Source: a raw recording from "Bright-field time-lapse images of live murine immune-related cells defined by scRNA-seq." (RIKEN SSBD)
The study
Single live mouse cells were filmed in bright field, then isolated by an automated cell picker and profiled by single-cell RNA sequencing, which gave each cell its type. One set covers three cell lines (T cell, leukemia, hematopoietic progenitor), apparently imaged as a mixture (inferred from the file name); another covers primary blood CD4+ T, CD8+ T and B cells.

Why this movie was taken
It is one of many recordings that pair a cell's label-free appearance over time with its sequencing-defined type; it was not chosen for a particular event. It shows one cell assigned to the T cell line. No treatment or control is recorded; medium, temperature and substrate are unknown. Nikon Ti2-E, 20x objective, one focal plane, greyscale transmitted light: brightness is optical contrast and depends on focus, not a reporter. 30 frames, 1 min apart, 0 to 29 min, none dropped or averaged. The field is 32 x 32 µm, enlarged 4x (bicubic) to 0.08 µm per pixel, so fine detail is limited; contrast is fixed. The crop appears re-centred on the cell in each frame (inferred), so travel across the dish cannot be read.

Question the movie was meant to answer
What do the outline, size and internal texture of this cell look like over 29 min, and do they change?

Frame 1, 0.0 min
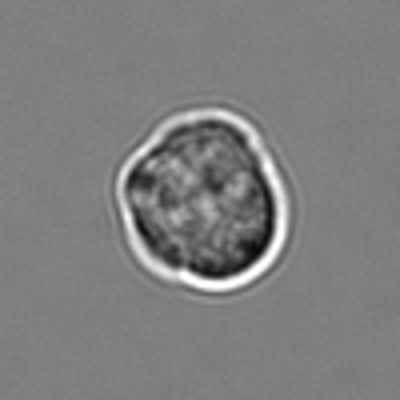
This is a single mouse T-line cell, a proliferating lymphoid cell held in shape by a contractile actin-myosin cortex beneath a flexible plasma membrane. In lymphocytes generally, a large nucleus fills most of the cell, with mitochondria, vesicles and a microtubule-organizing centre in the thin surrounding cytoplasm. Cortical tension pulls such cells toward a sphere, while local actin assembly or weakened membrane-cortex attachment pushes out ruffles or blebs, and both can remodel within a minute. Without label or stimulus, the recording asks how far this cell's shape and contents vary at rest before sequencing names its type.

The cell is now intact and compact, about 14.6 by 13.1 µm to the outside of its bright rim, with a continuous, sharply refracting edge that argues against lysis. It is not a perfect sphere: it bulges broadly on one flank, is flattened on the opposite upper flank and has a shallow notch along its lower edge, so cortical tension is probably uneven, although a single frame cannot show whether these are moving. It has no long protrusion or flattened lamella, so it is neither spread nor strongly polarized. The mottled interior fits organelles and chromatin overlapping in one focal plane; no nuclear boundary can be traced confidently, and I see no division furrow or apoptotic fragmentation.

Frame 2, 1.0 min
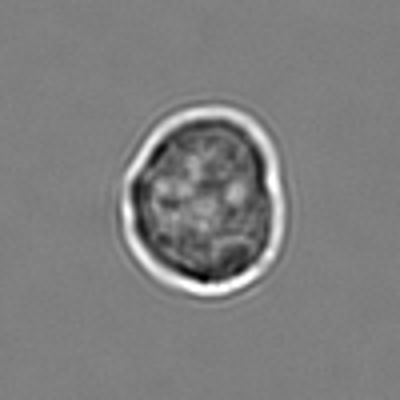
The cell is reshaping its surface within a minute. The broad bulge on its left flank has drawn back to a low corner and the lower notch has smoothed out, while the already flattened opposite flank has drawn in further to a shallow indentation. The body is about 0.7 µm narrower and 0.5 µm longer at nearly the same projected area, so it is now oval, roughly 15.1 by 12.9 µm. The uneven outline is therefore mobile. The likely cause is myosin pulling the actin cortex inward in one place while it yields in another, at a speed typical of lymphocyte blebs and ruffles; in suspended fibroblasts, cortical myosin II is known to deform the cell away from its rounded shape (PMC4275901). A tilting cell could also change the outline, and one focal plane cannot exclude that.

The contents have changed less than the edge: the pale patches at and right of centre keep roughly their places, which argues against a large roll. A dark, rounded area about 3 µm across, bordered by a pale arc, now lies near the lower right margin. It could be a surface bulge seen face-on or a large vesicle. The edge remains unbroken, so the membrane appears intact.

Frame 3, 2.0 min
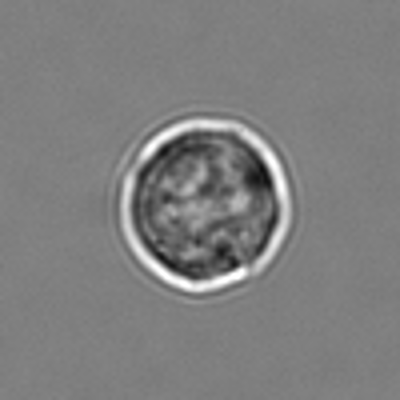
The cell has rounded up: its long axis has shortened by about 1 µm while its narrow axis has grown by only about 0.5 µm, leaving roughly 14.1 by 13.4 µm. Projected area falls by about 6%, which may mean that the cell became rounder out of the focal plane as well, so this need not be volume loss. Cortical tension has probably become more even. The right-flank indentation has filled out within a minute.

Rounding is incomplete. A sharp notch now interrupts the lower right edge, beside the dark rounded area, which has shrunk to a spot about 1 µm across. This modestly favours a surface bulge or fold over a large vesicle. The notch is probably a crease between neighbouring bulges; retained internal contrast argues against rupture. On the upper left flank the rim is dim and a faint contour stands about 1 µm outside it, probably a small bleb or ruffle.

The interior patches, including the pale one right of centre, are recognisable but turned together by roughly 10 to 15° clockwise. The contents have therefore partly turned within the plane, although such a turn cannot by itself make an oval outline rounder.

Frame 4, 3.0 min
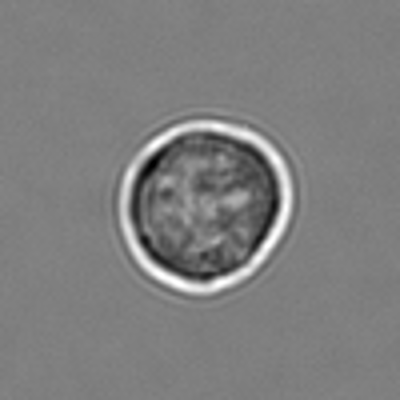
The cell has smoothed out the crease in its surface while keeping its size, about 14.2 by 13.2 µm. The sharp notch at the lower right is gone, leaving a continuous edge and a flattened, faintly indented flank. A tear is therefore less likely than a fold that opened as the cortex and membrane shifted. Rounding has not gone further: that flat flank leaves the cell slightly lopsided, so cortical tension probably still varies around it.

The faint contour outside the upper left rim has been taken back, and a dark crescent now marks the cell edge at the same site. A small bleb or ruffle drawn in to leave a fold would explain both, though a small focus shift could also alter the shading.

The interior changed less than the margin. The pale patch right of centre persists, though more elongated, and the small dark spot on the left and the dark patch near the centre have stayed close to their earlier positions. This argues against a large roll in this minute and favours local cortical remodelling. The dark patch beneath the upper right edge has faded. The dark spot by the former notch has faded too, which fits a surface fold better than a stable vesicle.

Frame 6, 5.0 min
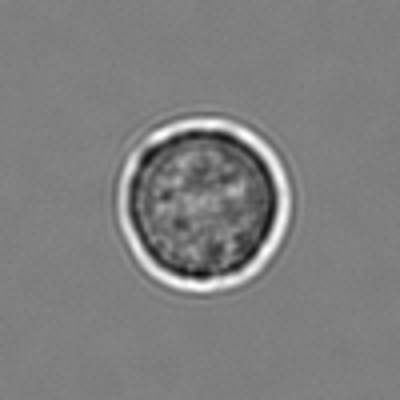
The cell continues to round up: the flattened lower right flank fills out over the two minutes, leaving a nearly circular outline. Its diameter stays near 14 µm, so there is no sign of swelling or shrinkage. Cortical tension is probably evening out as the earlier fold relaxes. Rounding also precedes mitosis, but I see no chromosome plate or furrow to support that.

One surface irregularity lasts longer than the others. The dark crescent beneath the upper left edge persists throughout and now sits beside a shallow dent in the outline. A local fold or indentation therefore looks more likely than the focus shift I considered earlier, perhaps where the cortex still pulls inward.

Inside, the small dark spot on the left holds its place, so the cell has probably not rolled far. The pale patch on the right fades and then returns more compact, and a second dark spot appears at lower left; organelles moving through the focal plane could explain both. The fine line parallel to the margin is probably diffraction, not the nuclear envelope.

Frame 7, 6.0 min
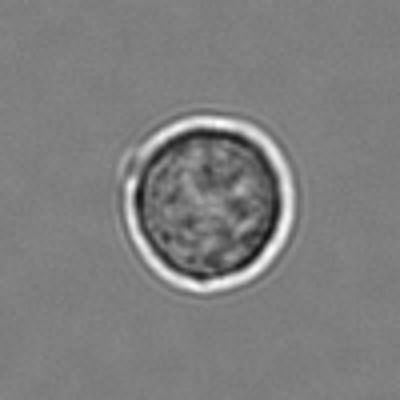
The cell has pushed out a small, faint protrusion from its upper left margin. It stands about 1 µm beyond the body along roughly 2 µm of edge, beside the earlier dent, while the dark crescent there has weakened. A weaker contour stood outside much the same place at 2 min, so this stretch of surface has probably protruded before. A bleb is plausible: where the membrane loosens from the cortex, or the cortex gives way, internal pressure pushes out cytoplasm. Its low contrast suggests a thin structure, so an actin ruffle seen edge-on or an attached vesicle also fits. My earlier idea that this site was simply being pulled inward now looks incomplete.

The body stays near 13.5 to 14 µm and its internal contrast remains, arguing against rupture or large volume loss. The small point at the lower edge has sharpened, so cortical remodelling is not confined to one place. Inside, the pale patch on the right persists while smaller spots rearrange, consistent with organelles shifting through the focal plane rather than a large roll.

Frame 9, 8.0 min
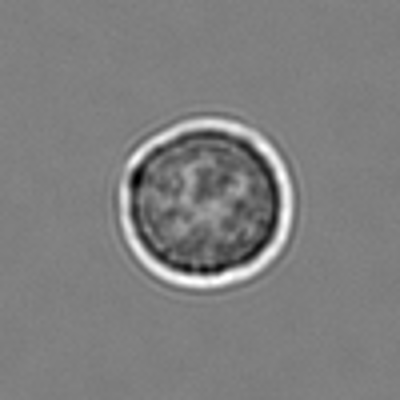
The cell has taken its small protrusion back into a continuous outline within two minutes. By 7 min only a faint rim remained outside the edge, and by 8 min the gap had closed, leaving a blunt corner with a dark spot beneath it. Blebs in other cells typically swell within half a minute and are drawn back over 1 to 2 min, as actin reassembles under the bare membrane and the cell retracts the new cortex (PMC4632591), so the timing fits. A folding ruffle would look similar; a vesicle that drifted away is less likely, because the corner and spot mark the same site.

The surface is still being remodelled elsewhere. The lower point blunted, the lower right flank flattened and then dipped slightly, and a shallow concavity now lies beside the corner. The cell is about 0.5 µm shorter and slightly wider, so its shape shifted with little change in area. The pale patches right of centre and upper left of centre persist but have turned together by roughly 10° anticlockwise, mostly in the last minute. That is a modest turn of the contents, not a large roll; the softer fine texture may reflect focus.

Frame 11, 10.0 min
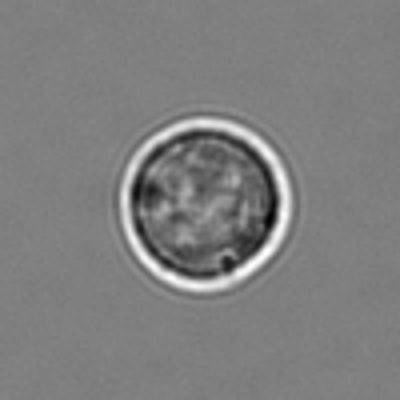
The cell regains a nearly circular outline while its left-hand surface goes through another small cycle. At 9 min the rim pinches and dims over the dark spot left by the retracted protrusion, with a trace of contour outside it. By 10 min the rim has closed, and a dark patch lies about 1 µm further in. This fits a second, weaker bleb or a local fold that deepened and then shifted face-on. Uptake of fluid in a membrane cup could look similar, but no separate vesicle can be traced.

A second dark spot, about 1 µm wide and capped by a pale arc, appears inside the lower right margin between 9 and 10 min. It resembles the feature seen there at 1 to 2 min, so another surface crease is likely.

The left-hand patches shift down while those on the right edge up: the contents turn as a group by about 13° anticlockwise over the two minutes, continuing the turn of the previous minute. The dark left spot slides the same way by about 10°, so a partial whole-cell turn, rather than cortical flow alone, explains much of its movement. The cell is about 0.3 µm longer without obvious swelling, and its rim is intact.

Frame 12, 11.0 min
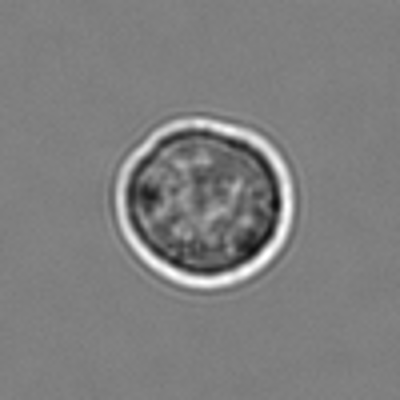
The cell has lost its near-circular outline within a minute: a shallow dent now interrupts the upper left margin, a gentler flattening has formed at the upper right, and a broad, low bulge lies between them. Myosin is probably tightening the cortex at the two flanks while the stretch between them yields to internal pressure. Because the body is only about 0.3 to 0.4 µm shorter and about as much wider, the shape is being redistributed without clear volume change. Rounding is therefore intermittent, which weakens the idea of a steady approach to mitosis.

The compact, pale-capped spot at the lower right has lost its outline and that margin is smooth, but a diffuse dark area beside it remains, so the structure may have spread or left focus rather than gone. The dark patch inside the left edge also persists without a matching dent in the adjacent outline, so an internalized pocket or organelle is now about as plausible as a face-on fold. With the central pale streak nearly in place, a large roll is unlikely; finer granules near the bottom may have moved into focus.

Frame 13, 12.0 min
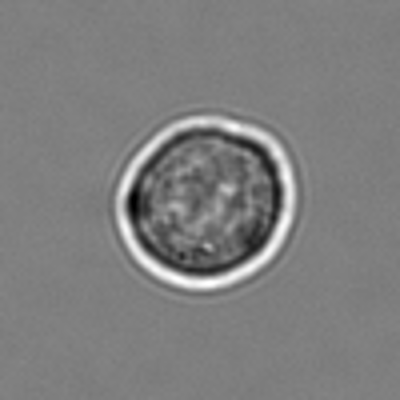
The cell is relaxing one surface dent while keeping another. The upper left dent has opened into a nearly straight flank within a minute, whereas the upper right flattening persists beside a more pronounced shoulder. Cortical tension probably eased on one side and stayed high on the other. The cell is about 0.4 µm longer along its oblique long axis and hardly wider, too small a change to claim swelling.

The dark patch inside the left margin is gone, and a dark thickening now sits on the rim about 1 µm further out, at a blunt corner. If it is the same feature, a surface fold turning edge-on fits better than an internalized pocket. The interior patches as a group, including the pale spot right of centre, also lie roughly 0.5 µm further left relative to the outline, so a small tilt of the whole cell toward that side would explain both shifts. Sharper granules near the bottom could be organelles entering focus, as such a tilt would allow.

A diffuse dark area remains inside the lower right margin.

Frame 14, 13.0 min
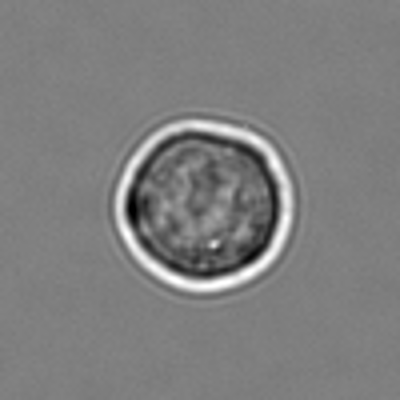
The cell keeps redistributing its surface at constant size, about 14 µm across in both directions. Its straight upper left flank has bowed outward again, while the upper right flattening has widened into a longer, nearly straight side ending at a blunt shoulder. Cortical tension has probably relaxed on one flank and persisted on the other, so the second site is now outlasting the usual one-minute dents.

The dark thickening on the left rim stays at its blunt corner, shifted down by roughly 0.5 µm, which supports a fairly stable fold there. The diffuse dark area inside the lower right margin has given way to a dark crescent on the rim itself, perhaps another fold turning edge-on, although tilt or focus could contribute.

Near the bottom, a small granule has become brighter and more compact and lies about 0.5 µm to the right; a refractile lipid droplet or vesicle entering focus is likely. The softer central texture also fits a slight focus change. The edge remains intact.

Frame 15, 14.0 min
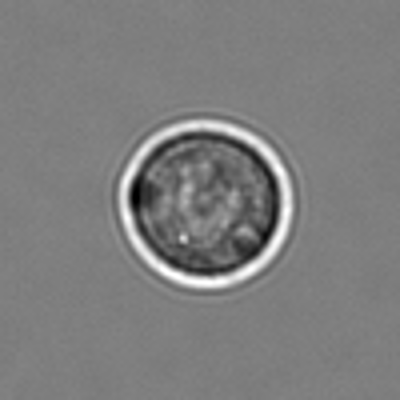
The cell has rounded up again within a minute: the upper right flank, flat since about 11 min, has bowed out and its blunt shoulder is gone, so that site held for roughly three minutes before cortical tension evened out. The cell measures about 13.5 to 14 µm, perhaps 0.3 µm less each way. Rounding, focus or slight compaction could explain that, so I would not call it volume loss.

The dark fold on the left rim persists, shifted up by about 0.7 µm and now shading further inward. The interior patches turn the same way, by roughly 6 to 10° clockwise, so a small turn of the whole cell probably carries the fold. At the lower right, the dark, pale-capped feature is back at about 2 to 3 µm across, as at 1 and 10 min. Its recurrence there suggests a preferred folding site or a lasting structure passing through focus, weakening my reading of it as unrelated brief creases.

The bright granule, if it is the same one, moved about 2.5 µm left. The turn would carry it only about 0.5 µm that way, so transport or cytoplasmic flow adds to it, although a second granule entering focus would look the same.

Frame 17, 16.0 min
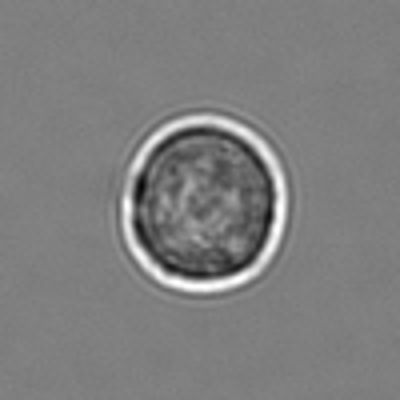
The cell has changed from nearly round to slightly oval over two minutes, somewhat more in the last: it is about 0.7 µm longer and 0.7 µm narrower, now roughly 14.2 by 13.1 µm. Projected area is almost unchanged, so this is redistribution rather than swelling. Myosin probably tightens the cortex along the two sides while the ends yield; a tilting oval cell could look similar, although the central dark spot and neighbouring pale streak remain in place.

The left-rim fold stays deep at 15 min, then loses its inward extension and thins by 16 min as the rim over it dims beside a low bulge. It may be opening, or turning relative to the focal plane. The lower right dark feature moves roughly 1 µm toward the bottom by 15 min, then blends into the texture there. Neither the interior patches nor the left fold turned during that first minute, so the feature moved on its own, and local cortical or cytoplasmic movement fits better than whole-cell rotation. A small crease at the lower left becomes a blunt corner.

The bright granule is gone by 15 min, probably out of focus, which leaves its proposed transport unconfirmed.

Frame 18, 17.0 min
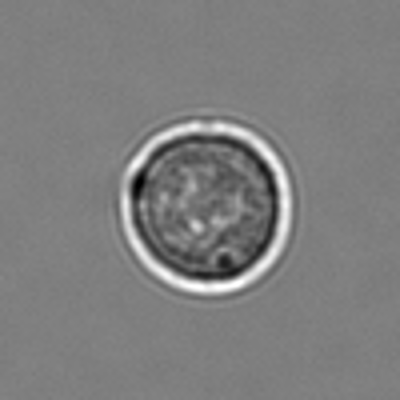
The cell has rounded up again within a minute, shortening by about 0.4 µm and widening by about as much, to roughly 13.9 by 13.6 µm. Cortical tension has probably evened out overall without clear volume change. The blunt corner at the lower left is now smooth, while a small, shallow notch dims the top rim, so local remodelling continues.

The left-rim fold is darker and thicker beneath a sharper corner, with a straightened flank above it. Local contraction has probably deepened it again, which argues that it had not simply opened.

Near the bottom, the dark, pale-capped feature has re-emerged as a compact spot about 1 µm wide, close to where it blended into the texture. This recurrence favours a lasting pit, fold or vesicle whose visibility varies with focus over unrelated creases. A bright granule has also appeared below centre, perhaps an organelle entering focus; I cannot confirm it is the earlier one. The pale patches left of centre persist, arguing against a large roll.

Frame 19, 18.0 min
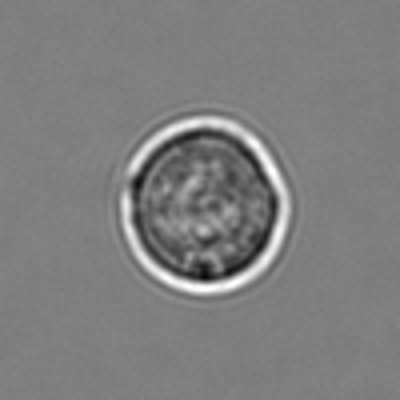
The cell has turned within the focal plane: its interior patches rotate together by about 20° clockwise in one minute, the largest coherent turn so far. The dark, pale-capped feature near the bottom moves about 1.7 µm to the left and down, which is what a 20° turn gives at its distance from the centre. It therefore behaves as part of the cell, either a pit or fold in the surface or a vesicle held near it. What drives the turn, the cell's own cortex or slight fluid movement, cannot be read here.

The fold on the left did not follow: its dark patch stays in place but shrinks, and the rim over it is dim and interrupted, much as at 9 min. Either the cortex there slid against the turning contents or a new fold or small bleb formed as the old one was carried off; preserved internal contrast argues against rupture. The bright granule, if the same one, did not follow either.

The outline changed too. The upper right side, evenly curved a minute ago, is nearly straight and ends at a blunt corner on the right. The flat stretch at 13 min lay about 45° away, so the same cortical patch could be involved only if it was carried round with the cell. The cell is about 0.4 µm longer with little change in width, and the notch in the top rim has gone.

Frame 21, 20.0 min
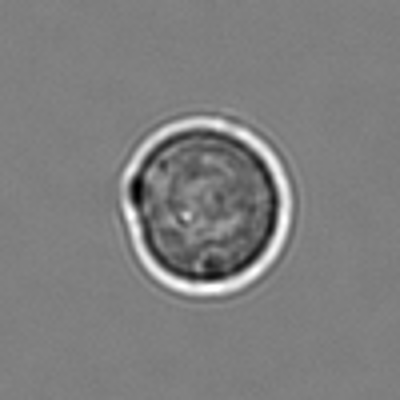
The cell goes on turning for another minute, then stops. By 19 min its contents have turned about 8 to 10° further clockwise; between 19 and 20 min they show no further clear turn but lie about 0.5 µm further right relative to the outline. The straight upper right flank bows out by 19 min as the neighbouring lower right flank straightens, and the corner between them shifts about 1.8 µm downward. The turn accounts for roughly half of that, so a travelling local contraction may add the rest. By 20 min both flanks are curved. Overall size is nearly unchanged.

The left fold again stays in place instead of turning. A faint contour lies outside its interrupted rim at 19 min, as at 6 min; by 20 min a continuous rim caps a low bulge over a larger dark patch, beside a shallow dent. My purely edge-on crease reading now looks incomplete: a small bleb, probably regaining actin cortex, fits too. A small dark spot appears inside the upper left margin.

Near the bottom, the dark, pale-capped feature follows the turn at 19 min, then sits slightly back and further inward, compatible with a tilting pit or a membrane-associated vesicle. The bright granule, if the same one, lies about 1.6 µm further left by 20 min; the softer surrounding texture suggests focus contributes.

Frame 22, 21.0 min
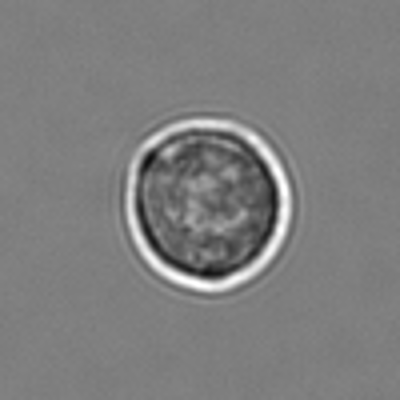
The cell has drawn in the bulge at its left fold within a minute, and that flank is now smooth and rather straight. This takes about 0.4 to 0.5 µm off the width and 0.4 µm off the length, leaving roughly 13.1 by 13.9 µm. The retraction fits a small bleb regaining its contractile cortex, which supports that reading over a purely edge-on crease; one frame cannot show volume loss.

A dark thickening now sits about 2.5 µm further up the rim at a blunt corner. The interior did not turn during this minute, so whole-cell rotation did not carry the fold there. The small dark spot that lay just inside that corner a minute ago is at nearly the same angle, so it has probably reached the edge; a fold travelling along the cortex remains possible. At the bottom, the dark, pale-capped feature has merged into the margin beneath a new blunt point, as a surface pit turning edge-on would. The upper right flank looks slightly straighter, but the change is weak.

The bright granule has disappeared and the central texture is coarser, probably from changed focus or tilt.

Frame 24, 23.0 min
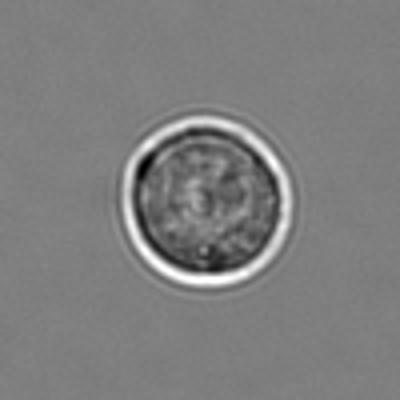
The cell evens out its outline by rounding the blunt point at the bottom. It first widens and lengthens slightly, to about 13.4 by 14.1 µm, then shortens by roughly 0.5 µm as the point becomes a broad arc. Cortical tension there is probably being redistributed, and the size changes are too small to claim swelling. A shallow dent beside the top at 22 min fills out within a minute, while the upper right flank ends at a blunt corner.

The contents now turn back the other way, by about 4° in the first minute and 11 to 16° anticlockwise in the second. The bottom dark patch moves about 10 to 15° with them in that second minute, so it still behaves as part of the cell. The upper left fold follows only slightly, shifting about 0.5 µm down the rim as its dark patch grows, so a locally held cortical crease is likely. The bottom patch stays even after the point disappears, so that point was not needed to explain it; a membrane-associated vesicle is as plausible as a pit.

A bright granule reappears just inside that patch and moves little. Pale arcs around a darker central area appear at 22 min and fade by 23 min; these could be organelles or part of the nuclear border passing through focus.

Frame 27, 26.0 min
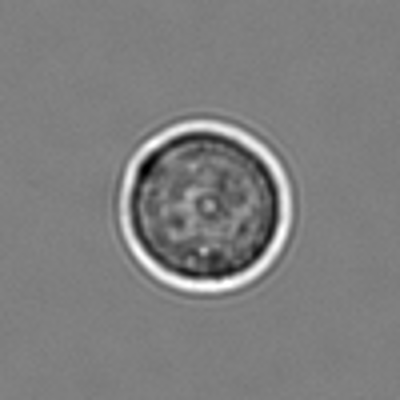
The cell holds its size, roughly 13.7 by 13.9 µm, and evens out its outline, with only faint straightening left along the upper right. Local contraction of the cortex is now weak or balanced. The upper left fold stays within about 0.5 µm, although its inward shading spreads and then recedes. It has held since 21 min, so this crease is much more stable than the early minute-long dents.

The contents rock beneath it. They turn a further 15° or so anticlockwise by 25 min, then about 7° back clockwise by 26 min. The bottom dark patch goes with them in both directions while lying further inside the rim, so it is probably anchored to the cell body and need not be a notch in the outline, whereas the fold barely follows. The neighbouring granule is lost at 24 min; a bright one lies about 2.4 µm to the right at 25 min, and one is back near the original site at 26 min. The rocking explains only part of this: either one organelle shuttles or different granules enter focus.

A dark ring about 1.5 µm wide with a pale centre appears mid-cell at 25 min and remains at 26 min. A vesicle, other organelle or nucleolus coming into focus is possible.

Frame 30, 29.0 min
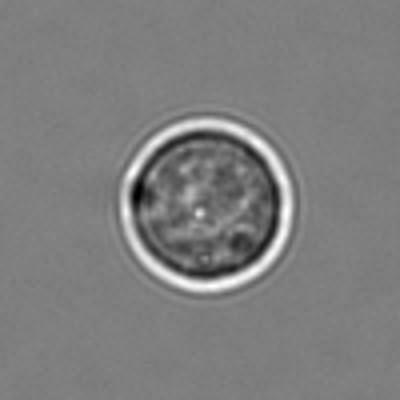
The cell turns its surface features together in the last minute, ending nearly circular. The left fold, almost fixed until 28 min, slides about 1.8 µm down the rim while the dark, pale-capped patch moves about 1.5 µm right and upward: roughly 20° anticlockwise for both. The contents just beneath the surface turn the same way by about 15°, but the deeper interior by only about 4 to 8°. A partial whole-cell turn is therefore likely, with the cortex probably moving further than the core; a turn about a tilted axis could look similar. This time the fold follows, unlike at 18 min, when the contents turned beneath it. The granule near the bottom did not follow, if it is the same one.

Before this, the contents turned about 8° anticlockwise by 27 min and then paused. Cortical tension stayed slightly uneven: a dent and small notch at 27 min gave way to a straight upper left flank and a lower right corner at 28 min, both smooth by 29 min. The central ring becomes a compact bright spot within about 1 µm, favouring a refractile vesicle or droplet crossing focus over a nucleolus.

Over 29 min, the cell repeatedly remodels its outline and texture but stays near 14 µm, with no visible spreading, division or lysis.

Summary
This T-line cell appears to be held near-spherical by cortical tension, probably from actin and myosin, which local contraction or weakening disturbs and then restores. At 0 to 1 min it was lobed and then oval, at most 15.1 by 12.9 µm to the outer rim. It rounded up by 2 to 5 min without visible loss of integrity.

One stretch of the left to upper left surface stayed active. A faint protrusion, probably a small bleb, stood out there at 2 min, more clearly at 6 min (taken back by 8), with traces at 9 and again at 19 min. A dark fold lay in the same region in most frames from 3 min on. The upper right flank flattened at 11 to 13 min and, nearer the right side, at 18 min. The cell also turned within the focal plane: roughly 20° anticlockwise from 7 to 10 min, about 30° clockwise from 17 to 19, then back in smaller steps from 21 min. A dark, pale-capped feature at the lower right or bottom moved with these later turns; the left fold did so only at times. Bright granules came and went. The cell ended nearly circular, about 14 µm across.

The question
The movie answers it clearly for outline, partly for size and only partly for texture. The outline changes within minutes: lobed at 0 min, nearly circular at 5, protruding at 6, flat-sided at 13 and 18, circular at 29. Projected area falls about 6% between 1 and 2 min, then stays within about 4 to 5% of its average, equal to a diameter of 13.5 to 14 µm. One focal plane gives projected size, so volume is not measured. Texture stays mottled but rearranges: compare the granule and rim fold at 13 min, the bottom dark spot at 18 and the bright central spot at 29. Part of the rearrangement is in-plane turning of the contents; focus, tilt and real organelle movement account for the rest and cannot be separated. No nucleus is clearly outlined. Three other T-line recordings from this dataset stay more irregular throughout, so this cell's smoothness should not be taken as typical of its type.

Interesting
1. The early lobes disappear within about 5 min and later deformations are shallower. The cell could be recovering from handling, or this could be chance fluctuation; three other T-line cells show no comparable rounding over their 30 min, which leans toward fluctuation. Confidence is high in the shape change, low in the cause. Testing: film many cells at known times after transfer, with and without myosin inhibition.

2. Bleb-like protrusion and folding recur on the left flank, and the fold can stay put while the contents turn, as at 17 to 19 min. This could mark a patch of weak or contractile cortex, perhaps a residual polarity, over which new folds form. Confidence is moderate to high for recurrence, low for mechanism. Testing: image F-actin, myosin and a centrosome marker in three dimensions.

3. The dark, pale-capped feature turns with the contents, clockwise at 17 to 19 min and back afterwards. It could be a membrane pit or a vesicle held beneath the cortex. Confidence is moderate to high that it is one structure from 17 min, lower for its earlier appearances, and low on its identity; what drives the turning, cell or fluid, is unknown. Testing: rapid focal stacks with a membrane dye, a fluid-uptake tracer and a nuclear stain, with nearby inert beads to reveal fluid movement.

